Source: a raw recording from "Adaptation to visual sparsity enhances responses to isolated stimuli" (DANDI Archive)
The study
The authors image genetically targeted neurons of the fly's motion-vision pathways while head-fixed flies view light and dark patterns, and ask how these neurons adapt to stimulus sparsity, that is, whether contrast changes are rare and isolated or dense. The optic lobe is built of repeating columns serving neighbouring points of the visual field, with ON (brightening) and OFF (darkening) pathways.

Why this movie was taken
It is one of many recordings across cell types, not chosen for what it shows; it may be uneventful. Living female, 2-7 days old; Tm1 neurons (OFF-pathway medulla cells) express GCaMP6f (brighter = more calcium; R41G07AD, R74G01DBD driver). One optic-lobe plane, 930 nm excitation. Top: fluorescence. Bottom: difference from each pixel's clip median (grey none, white brighter, black dimmer). The clip is 59.69 s, 195 frames, starting 8.7 min into a 15 min recording; 4 raw frames averaged per frame, about 0.31 s each at the stated 13 frames/s (the file also carries a conflicting rate of 3). Background subtracted, smoothed, fixed contrast. Stimulus identity and timing, scale and orientation are not recorded. Speckle is photon noise; paired black-white edges may be tissue motion; faint stripes may be stray stimulus light.

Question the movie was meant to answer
Does calcium in Tm1 neurons change during visual stimulation, and if so where, when and in which direction?

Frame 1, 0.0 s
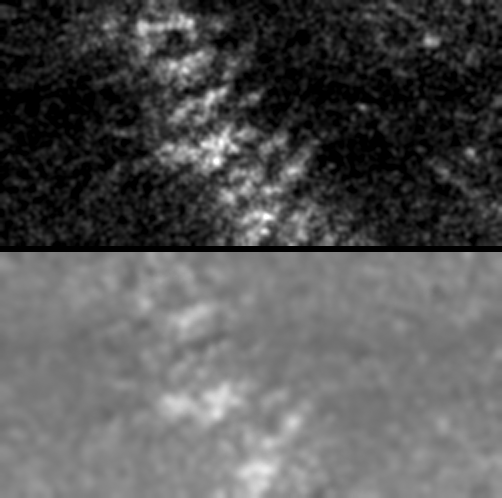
Tm1 neurons carry the news that a point in the visual field has darkened. Each medulla column has one. From other work, photoreceptors drive the lamina cell L2, L2 excites Tm1, and Tm1's cholinergic axon runs to the lobula, where it helps feed the direction-selective T5 cells. Darkening depolarizes Tm1, opening voltage-gated calcium channels, and GCaMP6f reports that calcium over a few hundred milliseconds, blurring rapid contrast changes together. The experiment asks whether these responses depend on how often contrast changes arrive, and so whether gain is already being adjusted at this stage, before motion is computed.

Here the labelled neurites form an oblique band of separate elongated clumps, probably the arbors or terminals of neighbouring columns within one neuropil layer; fainter profiles beyond it may belong to another layer. The columns are not all in the same state. Several clumps in the middle and at the lower end of the band, and one nearer the top, sit above their own clip median, so their calcium is probably elevated. The topmost clump fluoresces as strongly but lies close to its median, so its brightness mostly reflects resting signal and indicator level. Such a patchwork would fit local darkening reaching only some columns, but spontaneous activity or slight tissue movement could contribute, and one frame cannot separate them.

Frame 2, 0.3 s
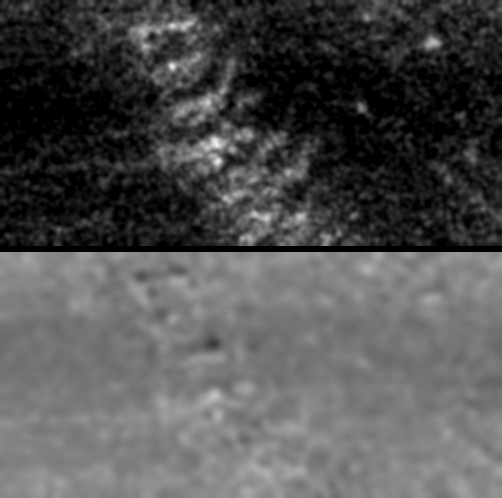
Calcium in the Tm1 columns that stood out before has probably fallen back toward baseline. The middle clumps, the one nearer the top and those at the lower end were broadly above their clip medians and are now close to them, with only small patches in the middle still raised. A drop within about 0.3 s is fast but plausible for GCaMP6f: once Tm1 repolarizes, its calcium channels close, pumps and buffers clear the calcium, and the indicator releases its own. That would fit the end of a brief local darkening, though the stimulus is unknown.

The tissue also moved, which weakens this reading. The upper clumps now carry paired dark and bright edges, and a thin neurite has become clearer beside the band, as if the plane had shifted slightly. Some of the loss may therefore be arbors leaving focus. The dark spots at those edges should not be read as Tm1 inhibition.

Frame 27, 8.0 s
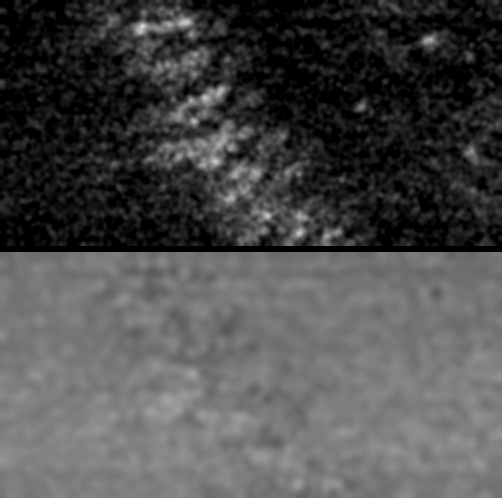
Single Tm1 columns are probably firing brief calcium transients at different moments, while the rest of the band stays near rest. At 1.5-1.8 s an arbor at the lower end nearly doubles, along with a weaker rise at the top; by 2.8 s both have faded and a neighbouring lower column is bright instead, and that one is quiet 0.3 s later. These signals rise without a matching dark edge and stay within one clump, so tissue motion explains them poorly. A middle arbor's rise at 0.6 s is less secure, because an unrelated fibre bundle far from the band brightens with it.

Such independence is what columnar wiring allows: each Tm1 follows mainly its own L2 input, so a small local darkening could depolarize one column and spare the next. Sparse local stimuli would fit, but so would spontaneous activity, since stimulus timing is unknown. Most of the calcium leaves within about 0.3 to 0.6 s of each peak.

Now a middle column and small patches at the lower end are only slightly above baseline, too weak to call a response.

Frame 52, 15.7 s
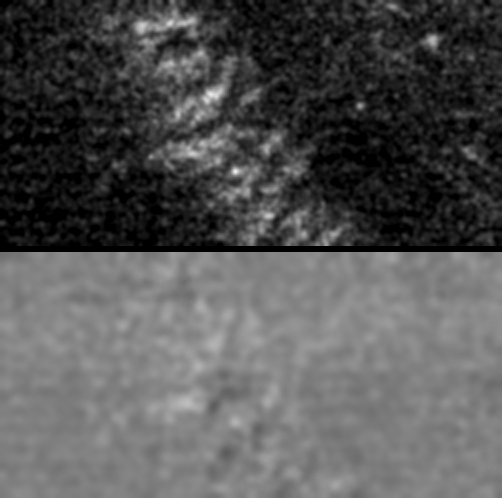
Most Tm1 columns stay close to resting calcium in this interval, but the topmost column rises briefly at 12.9 s. Its arbor gains over a third and is back near baseline by 13.5 s, while the columns below barely change, so a small local transient is plausible. Two columns farther down rise modestly together at 8.6 s, and upper-middle columns and the outer part of a middle arbor rise weakly at 15.7 s. These shared changes could be weak depolarization or a slight change of plane.

Middle and lower columns look slightly dim in patches from about 11.7 s, but no column falls beyond its usual fluctuation. Brightening is also an unlikely cause: in other work Tm1 terminals did not respond to bright bars, unlike Tm2 and Tm9 (PMC8371135). The dips are therefore not evidence of inhibition.

The resting arbors remain visible throughout and no lower column flares at any point, so the quiet probably reflects little effective OFF drive rather than lost focus.

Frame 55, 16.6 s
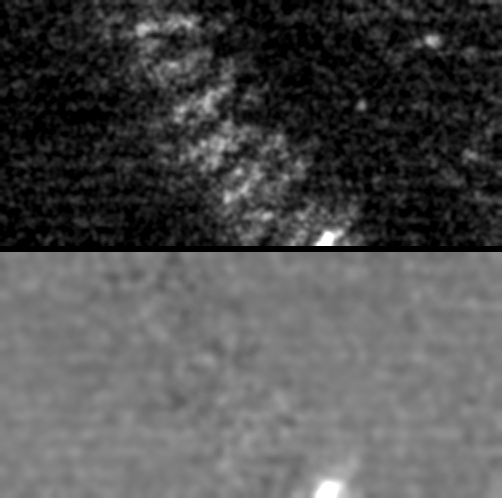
A single Tm1 column at the lower end of the band has abruptly loaded with calcium. It was near baseline at 16.3 s and 0.3 s later far exceeds any other arbor, while neighbouring columns stay near rest. GCaMP6f can rise that fast when strong depolarization opens many calcium channels at once. The flare has no matching dark edge and the other arbors barely shift, so movement is an unlikely cause, though the field edge cuts this arbor and hides part of it. A local darkening relayed through that column's L2 would produce this, but a spontaneous event would look the same.

The middle arbor that was weakly raised at 15.7 s brightened a little more and more evenly at 16.0 s, then returned to baseline by 16.3 s. That makes a small transient there somewhat more plausible than I suggested, although tissue movement may still contribute. The two columns peaked at different times, again consistent with separate inputs.

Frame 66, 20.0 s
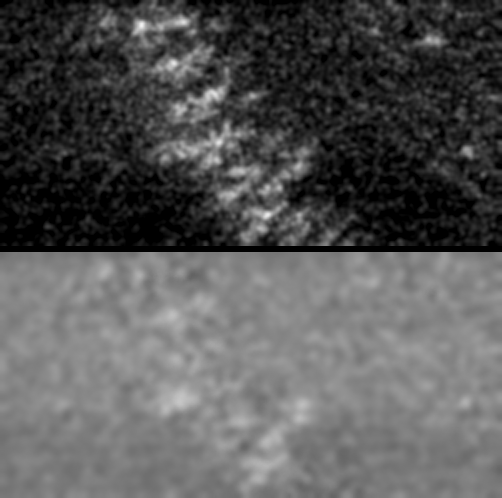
The lower Tm1 column cleared its large calcium load quickly: about 70% of the excess is gone within 0.3 s and nearly all of it by 17.2 s, while dim labelled processes remain at that site. Closure of calcium channels followed by extrusion and buffering would produce this, at a pace like that of the earlier flares. Because the field edge cuts this arbor, a small displacement could have hastened the apparent loss. A neighbouring lower column is slightly raised at 17.2 s, but too weakly to show spread. The band then stays near rest until 19.4 s.

At 20.0 s several columns are modestly brighter together, mainly the outer part of a middle arbor and a group at the lower end. Shared OFF drive could do this, unlike the earlier single-column flares. However, the arbors look sharper and the background is also lifted around the upper band, so refocusing and stray stimulus light probably contribute. One frame does not establish a coordinated response.

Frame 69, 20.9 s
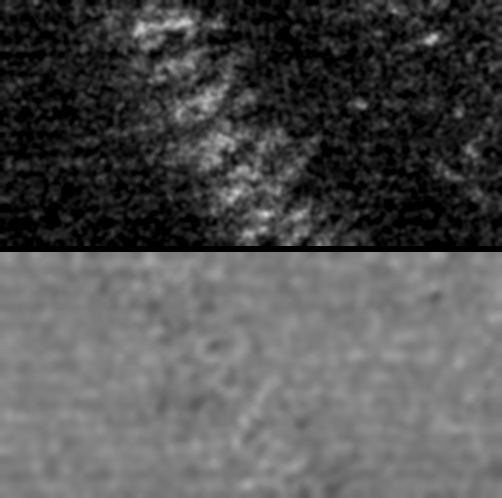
The Tm1 columns that brightened together at 20.0 s return to near-resting calcium, without recruiting others. The lower group has lost most of its excess by 20.3 s, while the outer part of the middle arbor is still weakly raised then and falls to or slightly below its median by 20.6 s. Such a decay fits calcium extrusion after a small, brief depolarization, and the stagger could mean that the columns' inputs ended at different times.

Stray light now looks a weaker explanation for those patches: the background over the upper tissue is lifted again at 20.6 s, yet the arbors do not brighten with it. Movement remains a strong alternative. The middle arbor loses its elongated outer portion and the lower arbors change shape, while by 20.9 s thin bright and dark outlines run along several columns, as expected if the plane shifted. The slight dips are therefore not evidence of inhibition, and a shared OFF response remains unproven.

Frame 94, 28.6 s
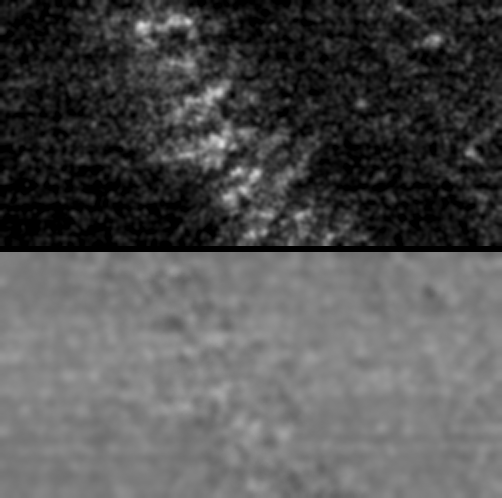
The Tm1 columns stay close to resting calcium for almost eight seconds, with nothing resembling the single-column flare at 16.6 s: no column rises by more than about half at any moment. The same arbors remain recognisable along the band, so lost focus is unlikely to explain the quiet. Weak OFF drive to these columns is more likely, but this does not show adaptation, because the stimulus is unknown.

The largest departures are short. An upper-middle column brightens by about a third at 24.0 s and is fading 0.3 s later, and the column above it by about half at 26.5 s. In both cases middle arbors rise weakly at the same time, and at 24.0 s an isolated profile far from the band is bright too, so weak calcium entry and a slight change of plane both remain possible. A spot in the topmost column at 22.2 s also coincides with a brightening of that distant profile, which favours focus there. The patches at 28.6 s are no larger than ordinary fluctuation.

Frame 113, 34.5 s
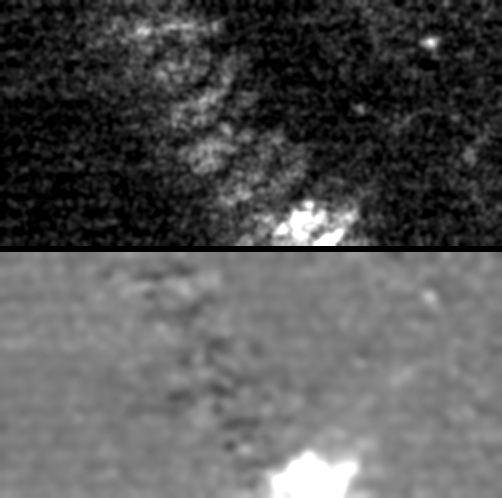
The Tm1 columns at the lower end of the band load strongly with calcium, in sequence. At 33.5 s only a small profile at the field edge is bright; it climbs to about 3.6 times baseline by 34.2 s as the processes on its far flank join in, while the next column inward stays at rest. At 34.5 s that column also loads, more than tripling within 0.3 s. The flare occupies sites where dim arbors were visible before, and the rest of the band has not moved nearly enough to bring it in, so strong depolarization is likelier than displacement. A dark feature crossing neighbouring points of the visual field could recruit columns in this order, but so could staggered spontaneous activity.

Earlier, the outer part of a middle arbor nearly doubled at 29.8 s and stayed raised for about 1.5 s, after a smaller rise in the edge column at 29.2-29.5 s. Labelled fibres far from the band did not brighten at the peak, so a local calcium rise is more plausible there than refocusing, though unproven.

The upper and middle columns now dim in patches and look blurred as the tissue shifts slightly, so movement explains this better than inhibition.

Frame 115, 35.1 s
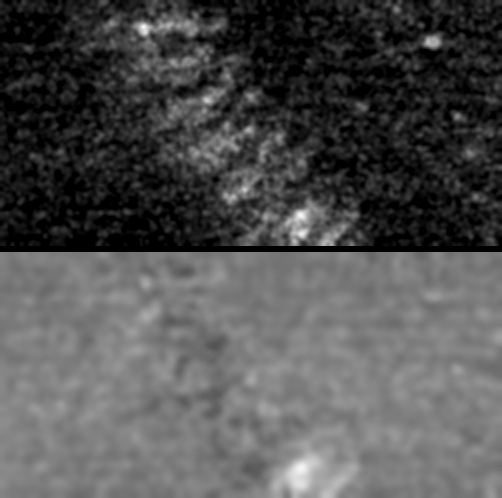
The Tm1 columns at the lower end of the band are clearing their calcium load, and not all at the same rate. By 34.8 s the profile at the field edge and the outer flank of the group have dimmed, while the main arbor stays intensely bright; by 35.1 s that arbor too has lost most of its excess, leaving a modest residue. The edge profile was bright first and fades early, which fits staggered inputs to neighbouring columns, as a moving dark feature could produce, but small shifts at the field edge could mimic its early loss.

The arbors remain visible at the same sites, so falling calcium explains the decline better than lost focus. Most of the fall takes about 0.6 s, similar to the 16.6 s flare, suggesting that strong drive has ended and extrusion now dominates.

Columns farther up the band are not recruited, so the activity stayed local. Their patchy dimming persists, although the distant profile has faded, and still does not establish inhibition.

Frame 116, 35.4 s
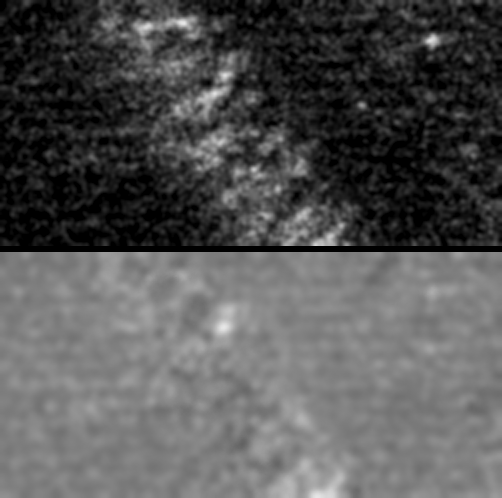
The lower Tm1 columns have nearly finished clearing their calcium. The main arbor that carried the flare has lost its bright core and keeps only a diffuse residue about 0.9 s after its peak, so strong calcium entry has probably stopped, leaving a slower tail of extrusion and GCaMP6f unbinding. The excess is now greatest in the processes at the field edge, which are no dimmer than before and perhaps slightly brighter; small renewed calcium entry or a shift at the cut edge could explain that.

In the upper part of the band, a short neurite segment at one end of a column brightens by about half within 0.3 s. The band has not been displaced, the segment keeps its place, and the rest of its column and labelled fibres elsewhere do not brighten in step, so a local calcium transient is likelier than refocusing, although the upper arbors do sharpen. The upper and middle dimming has eased with this sharpening, which further argues against inhibition.

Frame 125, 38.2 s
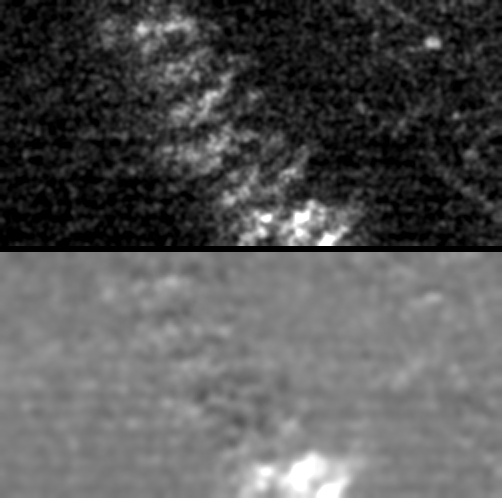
The lowest Tm1 columns load strongly with calcium again, less than four seconds after their last flare. They were back at baseline by 36.3 s; the edge column rises first, at 37.8 s, and by 38.2 s at least three separate bright clumps stand out, probably spanning neighbouring columns, the two outer ones more than two and a half times baseline. The other arbors keep their places, so renewed depolarization explains this better than movement. These columns can evidently respond strongly again soon after recovering, but without stimulus timing this says nothing firm about adaptation. Shared darkening or spontaneous activity both fit.

The upper column's transient peaks at 35.7 s, when its excess extends along the column, and mostly fades by 36.3 s. A separate column in the lower-middle band rises by about three quarters at 35.7 s and falls with it. Neither has a dark partner, so both are probably calcium, and the pair shows that columns some distance apart can be active together. Middle-column rises at 37.2-37.5 s and patchy dimming at 38.2 s remain ambiguous, with no convincing inhibition.

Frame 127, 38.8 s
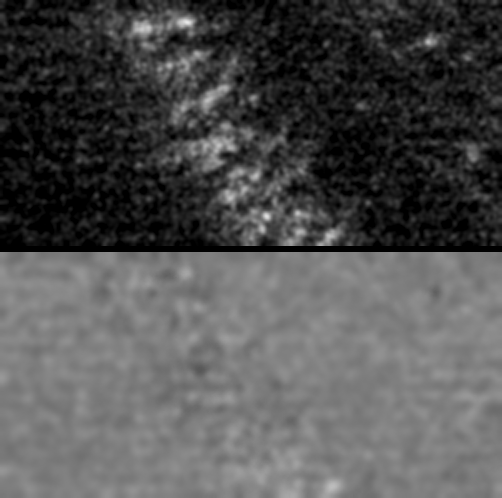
The lowest Tm1 columns shed most of their second calcium load almost at once, so the drive behind it was probably brief. By 38.5 s the intense clumps have lost most of their excess, and the clump nearest the rest of the band is almost back to baseline. By 38.8 s only the profile at the field edge is clearly raised. Dim arbors persist at all these sites, so falling calcium explains the loss better than lost focus. The 34.5 s flare kept its core for longer, perhaps because calcium entry lasted longer; absolute rates also depend on the uncertain frame rate.

The edge profile again holds the last excess, as at 35.4 s. Longer input or slower clearance in that column could explain the repetition, but the cut edge leaves this uncertain.

The middle columns change shape at 38.5 s, and their patchy dimming largely disappears by 38.8 s without a response there. Tissue movement therefore remains likelier than inhibition.

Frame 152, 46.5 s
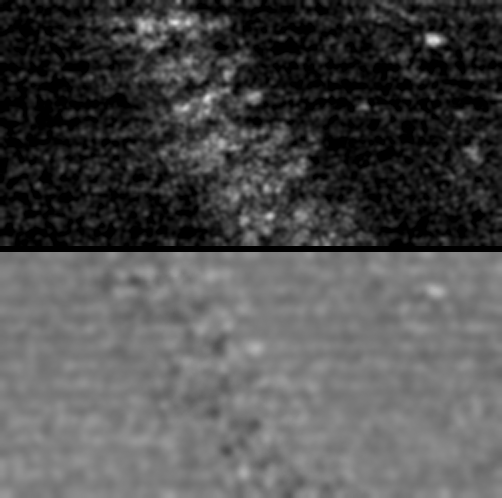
One Tm1 column at the lower end of the band takes up a large calcium load on its own. Its outer part doubles briefly at 39.4 s, and at 40.0 s an elongated process running out of the field edge triples, while its immediate neighbours, which flared with it at 38.2 s, rise only slightly. The load falls stepwise and is nearly gone by 40.9 s. The flare has no dark partner and the other arbors hold their places, so strong local depolarization is likelier than movement. Repeated local darkening or spontaneous activity could both drive it.

A smaller, ordered event follows: the edge column nearly doubles at 42.8 s, and the next column inward rises by about 70% at 43.1 s as the first declines. At 44.9 s a thin fibre running alongside the band, probably a Tm1 axon, triples for one frame in place while parallel fibres do not change, so it probably carried calcium of its own; the middle arbor nearest its course stays quiet.

By 46.5 s the arbors blur and dim patchily as the distant profile and a small spot beside the band brighten, so a focus shift explains the dimming better than inhibition.

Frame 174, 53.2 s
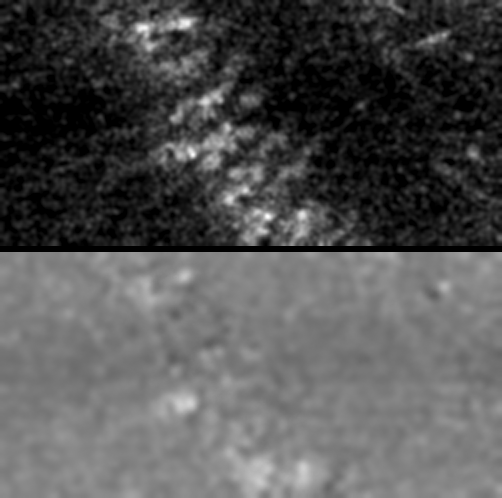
Two strong local calcium loads punctuate this interval at the lower end of the band. At 48.0 s the edge column flares after a weak start at 47.7 s, its outer part rising to about 3.6 times baseline, with a smaller rise in the next column inward; it loses most of this in 0.3 s, and a still more inward column rises weakly at 48.6 s. At 52.6 s the next column inward more than doubles while the edge column stays at rest, then falls to a third of that excess by 52.9 s. Neighbouring columns can therefore be driven together or apart, by local darkening or spontaneous activity. The topmost column also rises by about 40 to 50% at 49.2 and 52.3 s.

At 53.2 s several columns are modestly brighter together: the outer part of a middle arbor, two neighbouring lower clumps, one of them still recovering from its flare, and more weakly the topmost column. Middle and lower sites rose together at 20.0 s too, so shared OFF drive is plausible. Still, the arbors sharpen and the distant profile has become a thin streak, so a shifted plane probably contributes. Patchy dimming at 47.7, 49.8 and 52.0 s shifts between columns and does not establish inhibition.

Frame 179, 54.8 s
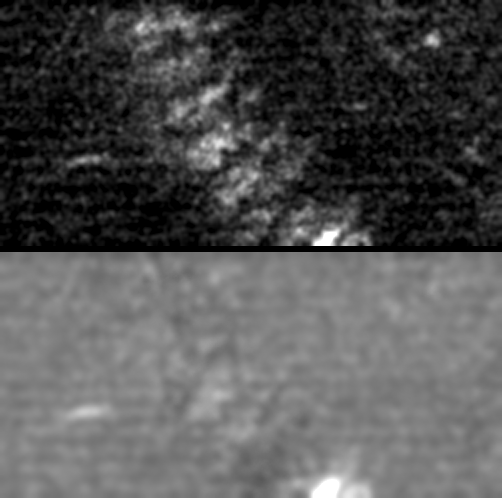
The edge Tm1 column at the lower end of the band takes up a large calcium load again, nearly 7 s after its flare at 48.0 s. It is only slightly raised at 54.5 s, then by 54.8 s has tripled and far exceeds every other arbor, with a rise in the adjoining profile. The other arbors barely move, so abrupt depolarization is likelier than displacement, whether from local darkening or spontaneous activity.

The joint rise at 53.2 s decays first: the lower clumps lose most of their excess by 53.5 s, the outer part of the middle arbor by 53.8 s. The 20.0 s pairing ended in the same order, which makes a repeated calcium response somewhat more plausible, though a recurring tissue shift could also repeat.

At 54.8 s the thin fibre beside the band rises about fourfold, and the core of a middle arbor rises modestly. The fibre brightens along its usual course while parallel fibres stay unchanged, so a whole-plane shift explains it poorly. It is probably a Tm1 axon carrying calcium, perhaps that of the middle column or of a cell whose terminal lies outside the plane. Weak dimming next to the flare does not establish lateral inhibition.

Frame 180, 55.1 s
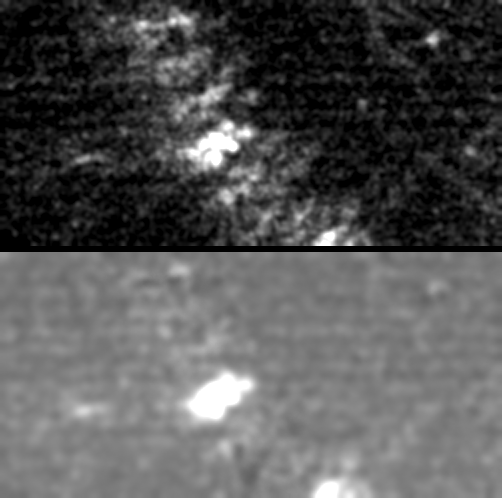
A middle Tm1 column takes up a large calcium load within 0.3 s, more than doubling, and is the strongest flare so far away from the lower end of the band. Its whole arbor brightens, from the outer part through a short inward extension, as expected if depolarization opens calcium channels throughout the terminal. The arbor lies wholly inside the field, keeps its place and has no dark partner, so movement cannot readily explain it. The modest core rise at 54.8 s was probably this transient's onset. The thin fibre beside the band stays as bright as it was then, so axon and terminal may belong to one active cell, although that fibre brightened at 44.9 s without this arbor.

The lower edge column is already losing calcium but remains clearly raised. The columns between the two change little, apart from a modest rise beside the flaring arbor, which argues against activity spreading along the band or one dark edge sweeping smoothly across it. Separate local darkenings would fit, as would independent spontaneous events. Weak dimming between them still does not establish inhibition.

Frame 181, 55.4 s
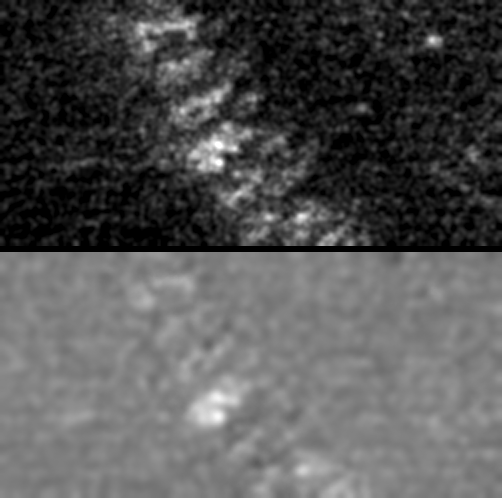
The middle Tm1 column is already clearing its calcium, so the strong drive behind its flare was probably brief. Within 0.3 s its arbor loses at least 55% of its excess, and the short inward extension and the fibre beside the band fall by similar fractions, about 60 to 65%. That common pace fits calcium entry stopping throughout an active cell, with extrusion and indicator unbinding then setting the decline, if the fibre is that cell's axon. Two granular spots in the main arbor hold the most residue, but the peak was bright enough to clip, so small differences between parts are not secure. Because this arbor lies wholly inside the field and stays at its site, it supports fast clearance better than the cut lower arbors did.

The lower edge column has lost about three quarters of its excess 0.6 s after its peak. A neighbouring lower clump is now modestly raised, which could be a small, separately timed transient. The upper arbors sharpen into thin bright and dark lines, so slight movement contributes there. The faint dark patches between columns do not establish inhibition.

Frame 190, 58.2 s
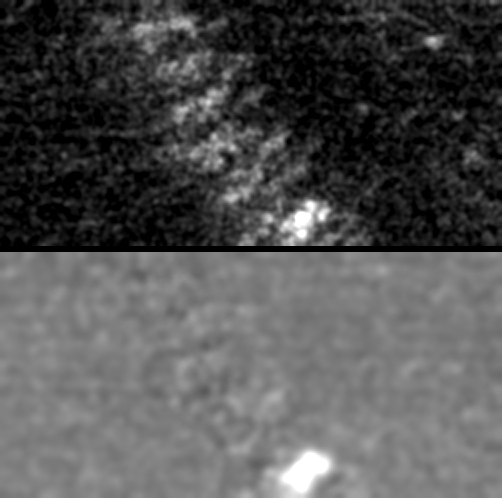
A Tm1 column at the lower end of the band takes up a large calcium load at 58.2 s, nearly tripling within 0.3 s of being only faintly raised. This clump had already risen by about 80% at 55.7 s, following its small rise at 55.4 s, while the edge column that flared at 54.8 s now stays near rest. The other arbors hold their places closely enough that strong local depolarization is likelier than movement, whether from local darkening or spontaneous activity.

In between, the middle column nearly reached rest at 55.7 s and then loaded again at 56.0 s, almost doubling, together with a second flare in the edge column. The thin fibre beside the band also fell and rose in step with the middle arbor while parallel fibres did not change, which strengthens the view that it is an active axon. Calcium probably entered all three again. They fall sharply by 56.3 s, and the two arbors are close to rest by 57.2 s, the fibre keeping a weak excess. The repeated near-coincidence hints at linked inputs, but chance remains possible. The topmost column's weak rise at 56.6-56.9 s and the later patchy dimming remain ambiguous.

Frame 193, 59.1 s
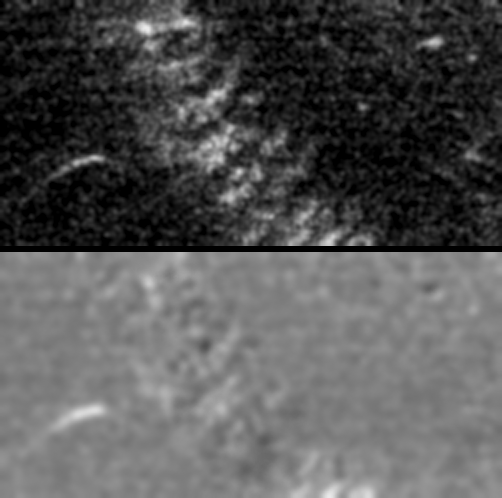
The lower Tm1 column holds its calcium load for one more frame, then clears it. The arbor is still intensely bright at 58.5 s, so calcium probably kept entering, or the indicator stayed near its peak. By 58.8 s about a third of the excess is left, and by 59.1 s little remains. The dim arbor stays in place, so extrusion after the drive ended explains the fall better than lost focus.

At 59.1 s profiles at the field edge are raised, one of them ring-like, probably a small transient in the neighbouring column that began at 58.8 s. The thin curved fibre beside the band brightens about fivefold in the same frame. It keeps its position, and fibres running parallel to it do not change, so a calcium transient in one axon is likelier than a plane shift. This time the middle arbor barely rises, so the fibre need not belong to that column; its terminal may lie outside the plane.

Across the clip, the convincing signals are brief, local calcium rises, mostly in the lower columns. Without stimulus timing they cannot be called visual responses or evidence of adaptation, and no decrease convincingly shows inhibition.

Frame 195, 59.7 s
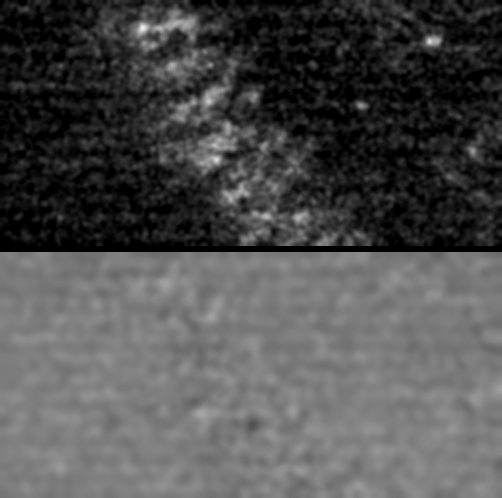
The Tm1 columns end the clip near resting calcium, with no arbor clearly above or below its median at 59.7 s.

The profiles at the lower field edge lose most of their excess by 59.4 s, as a small transient in the edge column would. The fibre beside the band still holds about 70% of its excess then and is back at baseline 0.3 s later. Its loss is as quick as that of the flaring arbors and happens without any change in parallel fibres, so calcium leaving one axon explains it better than tissue returning to its plane. Middle and upper-middle columns are weakly and diffusely raised at 59.4 s and settle by 59.7 s; a slight focus change explains them at least as well as shared depolarization.

The arbors remain visible at their usual sites, so the earlier flares left no obvious lasting shift in resting calcium. This return to rest reveals nothing about adaptation.

